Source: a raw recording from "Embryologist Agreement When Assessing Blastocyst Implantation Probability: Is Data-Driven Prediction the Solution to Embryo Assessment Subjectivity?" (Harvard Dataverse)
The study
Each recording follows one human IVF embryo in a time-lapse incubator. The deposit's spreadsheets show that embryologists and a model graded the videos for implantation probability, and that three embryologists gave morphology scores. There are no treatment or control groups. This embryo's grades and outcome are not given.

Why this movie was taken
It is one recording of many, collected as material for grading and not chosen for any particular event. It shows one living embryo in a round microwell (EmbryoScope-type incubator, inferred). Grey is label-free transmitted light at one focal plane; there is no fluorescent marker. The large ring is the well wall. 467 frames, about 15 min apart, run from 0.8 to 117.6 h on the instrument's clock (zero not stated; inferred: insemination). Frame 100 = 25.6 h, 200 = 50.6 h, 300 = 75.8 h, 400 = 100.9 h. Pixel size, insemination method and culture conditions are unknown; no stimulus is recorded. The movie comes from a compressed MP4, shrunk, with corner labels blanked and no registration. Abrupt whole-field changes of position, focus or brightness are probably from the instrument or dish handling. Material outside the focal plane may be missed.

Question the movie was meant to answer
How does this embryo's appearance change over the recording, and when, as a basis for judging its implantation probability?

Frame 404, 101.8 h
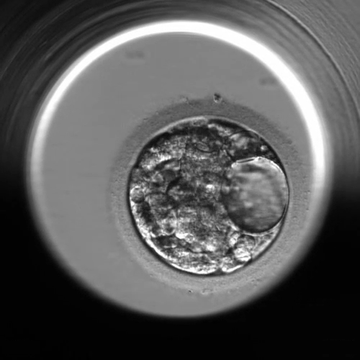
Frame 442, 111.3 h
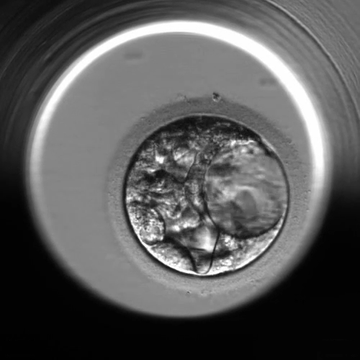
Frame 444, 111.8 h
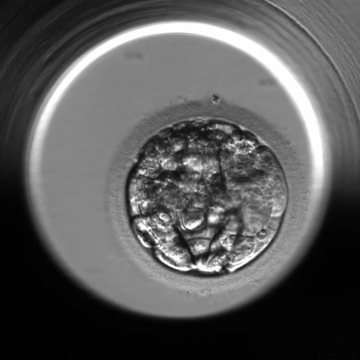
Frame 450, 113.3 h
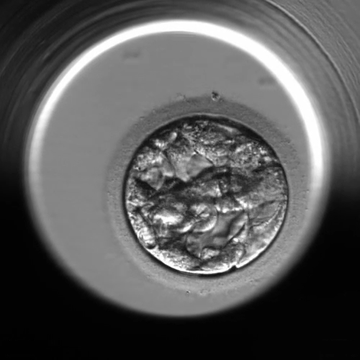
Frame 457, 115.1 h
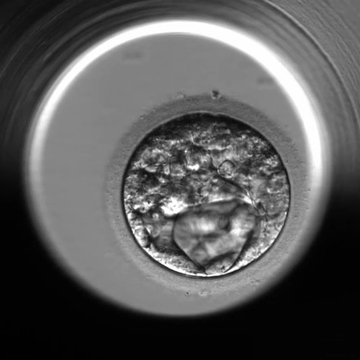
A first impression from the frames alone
Two fluid systems with independent pressure in one embryo. Seen: while the embryo narrows and the angular spaces largely close at 105.8-106.8 h, the large compartment does not shrink, and it widens to about 1.3 times its diameter between 101.8 and 111.3 h. Its outline is round and taut, while the other spaces are angular with thin stretched membranes. Inference: the compartment is sealed off from the leaky intercellular spaces, as a giant intracellular vacuole or separately sealed lumen would be. A large clear cavity could therefore be scored as a blastocoel when the true, leaky blastocoel is the less conspicuous space next to it.

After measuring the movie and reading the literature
Giant cell vacuole may mimic an embryo's cavity
In one human IVF embryo, a bubble first seen inside a single cell grew into the largest clear space, showed no measurable shrinkage when the embryo narrowed once, then vanished within 15 minutes while a neighbouring angular space stayed open.

Human embryos normally make their first cavity by pumping fluid between cells. In this one embryo the most conspicuous clear space on day 5 probably had another origin.

The limits come first. There is one focal plane and no membrane label, pressure was not measured, and the test that would compare the two kinds of space directly failed, because segmentation could not find the angular spaces even where they are visible. Projection could hide shrinkage or superimpose two compartments.

The first reader's description holds. From 101.8 to 111.3 h the round compartment widened 1.32-fold (hand-fitted ellipses). At 105.8-106.8 h the embryo's outline lost 5-6% of its area, against frame noise of 0.4-0.7%, while the compartment went from 4750 to 5026 px2, unchanged within reading error of about 5%. Angular spaces are seen closing. The only number for them is a granularity proxy that falls as the embryo swells (Spearman -0.66; frame-to-frame -0.34).

Frames outside the first reader's window add to this. At 81-85 h the compartment is a round vacuole inside one outer blastomere. At 95-97 h it becomes two clear bodies, then one ovoid with an internal arc; division of the vacuolated cell is a guess. After 111.3 h it disappears within one interval, while a lower angular space stays open.

Two results count against full independence. The compartment kept its size in 1 of 2 embryo narrowings and was lost at the start of the other. And an angular space also stayed open through two later narrowings (frames 453-454 and 457-458), so surviving a narrowing does not prove a seal. The case for a separate compartment rests mainly on its origin inside a cell and its sudden, selective loss.

A giant cytoplasmic vacuole, single or paired, is the best explanation (about 70%); a sealed extracellular pocket formed at 95-97 h is next. 'Independent pressure' is not supported as stated. None of three other embryos shows such a compartment.

The nearest paper I opened, PMC9627164, describes day 3-4 vacuoles up to 86 um in human time-lapse. Mouse embryos reduced to one cell inflate vacuoles to blastocoel size (PMC8096435). What is left as new is the side-by-side record of one vacuole and the forming cavity. My search covered open papers only, and the source paper could not be read.

A round clear space that began inside a cell might be mistaken for a blastocoel. Whether any grader did so was not tested.

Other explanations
1. Separately sealed extracellular pocket between flattened outer cells, formed at 95-97 h when the vacuolated cell divided or opened: 17%. For: two clear bodies then one; clear-domed cells at the right edge after the loss. Against: vacuole origin and round rim, neither decisive after 97 h.
2. Part of the ordinary blastocoel with slow or narrow exchange: 9%. For: in two other embryos separate spaces later join; angular spaces also differ among themselves in surviving a narrowing. Against: vacuole origin; loss without loss of the neighbouring space at 442-443.
3. Out-of-plane volume change, rotation or local focus hiding shrinkage or mimicking loss: 4%. For: single plane. Against: background shift <=0.45 px with stable brightness; lower angular membranes stay sharp at 443. Whole-field checks do not exclude local rotation.

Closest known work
Nearest: PMC9627164 (opened), time-lapse of 5,703 human embryos, 796 with vacuoles on Days 3-4, 5-86 um. Same: day-3/4 vacuole in a human embryo that goes on to form cavities. Left as new: following one vacuole beside the forming cavity through a narrowing and its sudden loss (not in the passages read).
PMC8096435 (passages opened): single-celled mouse embryos (Myh9/Myh10 loss or fused wild type) inflate cytoplasmic vacuoles to blastocoel-like size; membranes carry ATP1A1 and AQP3. Same: blastocoel-sized intracellular fluid. Different: mouse, no coexisting blastocoel.
PMC6912163 (passages opened): mouse cytoplasmic vesicles released into the nascent lumen. Different: small vesicles, mouse.
PMC13287814 (passages opened): vacuoles several microns wide and V-ATPase in human blastoid cavitation, exocytosis suggested. Different: scale and system.
PMC10546075, PMC6993169 (search openings only): spontaneous collapse of whole human blastocysts.

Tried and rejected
First outline tracer latched onto internal edges, discarded. Second overestimates the top edge, so a sector without the top is also reported. Automatic compartment rim is unstable; hand ellipses were used, not blinded. Texture segmentation of angular spaces failed its visible-case check. Stage movement or whole-field brightness change rejected as cause. Faster cavity growth after the loss: not supported by the sector measure.

